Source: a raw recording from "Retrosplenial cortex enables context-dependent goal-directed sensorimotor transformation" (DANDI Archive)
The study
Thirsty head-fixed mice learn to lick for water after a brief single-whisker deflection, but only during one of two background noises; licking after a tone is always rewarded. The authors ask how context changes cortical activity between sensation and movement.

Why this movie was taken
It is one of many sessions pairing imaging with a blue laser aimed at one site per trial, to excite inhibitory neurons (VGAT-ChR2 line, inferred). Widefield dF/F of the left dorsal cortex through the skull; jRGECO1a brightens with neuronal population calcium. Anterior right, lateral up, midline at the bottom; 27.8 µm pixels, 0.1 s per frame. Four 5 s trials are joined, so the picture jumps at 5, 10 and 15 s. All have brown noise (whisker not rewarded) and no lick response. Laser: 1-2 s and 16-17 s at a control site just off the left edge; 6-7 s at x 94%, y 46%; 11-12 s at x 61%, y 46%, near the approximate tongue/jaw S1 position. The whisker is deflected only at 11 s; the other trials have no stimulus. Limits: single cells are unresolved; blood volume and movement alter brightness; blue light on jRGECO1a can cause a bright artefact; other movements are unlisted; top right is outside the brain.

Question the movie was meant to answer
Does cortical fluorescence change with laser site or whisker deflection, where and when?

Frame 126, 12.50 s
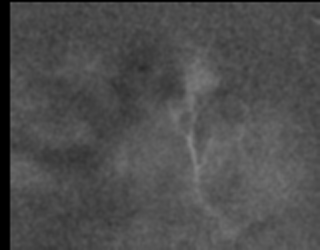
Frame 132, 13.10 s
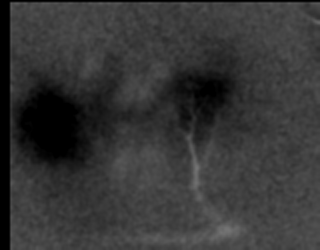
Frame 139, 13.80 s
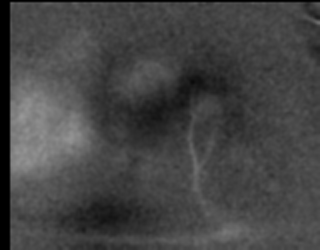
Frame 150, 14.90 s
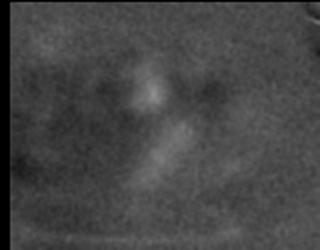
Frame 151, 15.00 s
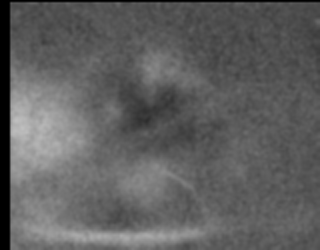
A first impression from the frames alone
A trough that appears after the laser seems to migrate posteromedially while its starting point recovers. Well after light-off, cortex at the former target darkens (12.7-13.1 s). By 13.6 s dark lobes also lie posteromedial to it, by 13.8 s the trough curves around a recovering core, and by 14.2 s the target is bright while a weaker dark patch lies farther posteromedially. This resembles a slowly moving pause or a refractory zone following re-activation. Independent patches appearing in turn, or dilated vessels draining at different times, could look the same. Its steps of about 1% in 0.1 s are fast for blood alone.

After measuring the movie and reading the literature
Dark patch after laser: drift weak, cause unproven
In one trial a patch of cortex went dim about 0.7 s after a laser pulse and the dimness reached neighbouring cortex slightly later, but large dim patches also cross the same place without laser, and one trial cannot show whether the light caused this one.

What decides the cause, many trials at this laser site with sham timing and a blood signal, is not available: this is one event in one trial. One further count went partly against my first reading, and I have lowered it.

The darkening is genuine: far above noise, nearly 10 mm² at its peak, and clipped by the display floor. It begins 0.7-0.9 mm anterolateral to the target at 12.7 s, takes in the target at 13.1 s and then posteromedial cortex. A delay exists: the posteromedial point darkens 0.40 s after the start site, though the time-centres differ by only 0.18 s. But the start site stays dark until 14.1 s, after the posteromedial lobes have recovered, and the centre turns back. This is not a zone that travels away from recovered tissue.

Is it special to the laser? In the jRGECO1a movies I counted 12 other troughs of at least 0.3 s at the start site, 5 in the same mouse with no laser. One of the 12, at 8.55 s in the no-laser movie, matches in duration (1.2 against 1.1 s), is larger, and curves around a similar bright core. Against that, only 2 of 12 lasted 0.7 s or more, and of the 5 that reached the posteromedial point none showed this event's delay. So large troughs at this place without laser are seen; an exact copy of this sequence is not.

A regular after-effect of the laser also lacks support: 0 of 5 on-brain laser trials at other sites had a trough at the target, and no separate rebound is visible here. Those sites do not test this one. Rebound after photoinhibition is established (PMC6892606).

Blood probably contributes. A branching vessel brightens relative to its surround and peaks at the trough's deepest point; interneuron stimulation is known to move arterioles (PMC4933561). Steps of 1-1.6% in 0.1 s, and darkness ending before the vessel signal, argue against blood alone. That the fast part is neuronal is inferred. Movement is unlisted and untested, and this is the clip's only whisker trial.

Averaging and baseline choices would not create so large a patch, but could distort delays of one or two frames.

The source paper passages read stop at 120-300 ms. Regional silent states of hundreds of milliseconds are known, including in resting wakefulness (PMC5401891). My verdict: ongoing activity is the likeliest cause at about 55%, a laser after-effect about 20%. Only the delay after this one trial would be new, and it is unreplicated.

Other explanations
1. Laser after-effect (pause or refractory zone after rebound), about 20%. For: starts 0.7 s after light-off, sustained, with a posteromedial delay not matched in 5 comparable troughs; rebound after photoinhibition is known. Against: no separate rebound is resolvable (3.5 at 12.1 s to 0.9 at 12.6 s, with one +0.2 step at 12.3 s); it begins off target; 0 of 5 other on-brain laser sites show a site trough. Those are other sites, some in other mice, so this does not test this site. Relative to their pre-laser level, two sites fell (-1.29, -1.67), but from high pre-laser baselines; others were +0.47, +0.13, -0.28.

2. Slow blood response, about 10% as main cause, about 35% as a contribution. For: contrast of the branching vessel below the target rises from 0 to 0.61, peaks near 13.2 s, when the trough is deepest, and decays by 14.9 s; other trials stay within -0.23 to +0.12. Against: steps of 1-1.6% in 0.1 s; darkness ends at 14.2 s while the vessel is still bright.

3. Movement or whisker-linked activity, about 12%. This is the only whisker trial in the clip; movements are unlisted, so untested.

4. Artefact recovery, drift, splicing or baseline, about 3%. The light artefact fades in about 0.5 s; no trial join lies in 12.7-14.4 s.

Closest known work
Nearest, PMC5401891 (opened): slow waves alternating active and silent states for hundreds of ms, spreading over areas of variable size, and also occurring in resting wakefulness. Same: duration, regional patches, spread. Differs: voltage imaging from anaesthesia to awakening, active events analysed. Left as new: at most the posteromedial delay after this laser trial, n = 1.
- PMC8055070 (opened): delta-band waves in anaesthetised mice, mostly front-to-back, with local sources and sinks.
- PMC8385384 (opened): spontaneous widefield calcium flow in an adult mouse; activity fronts rather than troughs.
- PMC6892606 (opened): VGAT-ChR2 rebound excitation decaying over hundreds of ms; no later moving trough in the passages read.
- PMC4933561 (opened): VGAT-ChR2 stimulation gives arteriole dilation then constriction, and its LFP showed no response timed to light-off.
- PMC12369306 (abstract opening only): rebound in V1.

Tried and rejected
- Clean posteromedial travel: onset/offset fits R² 0.27-0.38, centroid reverses, start site recovers last. Not fully rejected: point-to-point onset lag is 0.40 s.
- My first wording, that similar troughs move the same way without laser: weakened by a check (0 of 5 with the delay) and narrowed.
- General post-laser trough at the laser site: 0 of 5 other jRGECO1a sites.
- Blood only: steps too fast, darkness ends before the vessel signal.
- Averaging and excerpting: no projection is used. Averaging 5 raw frames limits timing to 0.1 s (0.15 s in the no-laser movie), so 0.1-0.2 s lags are 1-2 frames, while 0.40 s is 4. The display floor clips depth and makes centroids and time-centres less exact. The 25th-percentile baseline differs between clips, so absolute thresholds are only roughly comparable; z-scored thresholds gave the same 5 events in the no-laser movie, but 8 instead of 1 in rec_16214063 and 1 instead of 3 in rec_16214017. None of these would create a patch this large, but they could exaggerate or hide the small delay. The clip is 4 selected trials.
- Frame-step comparison across movies is only a rough guide, as clips differ in range.

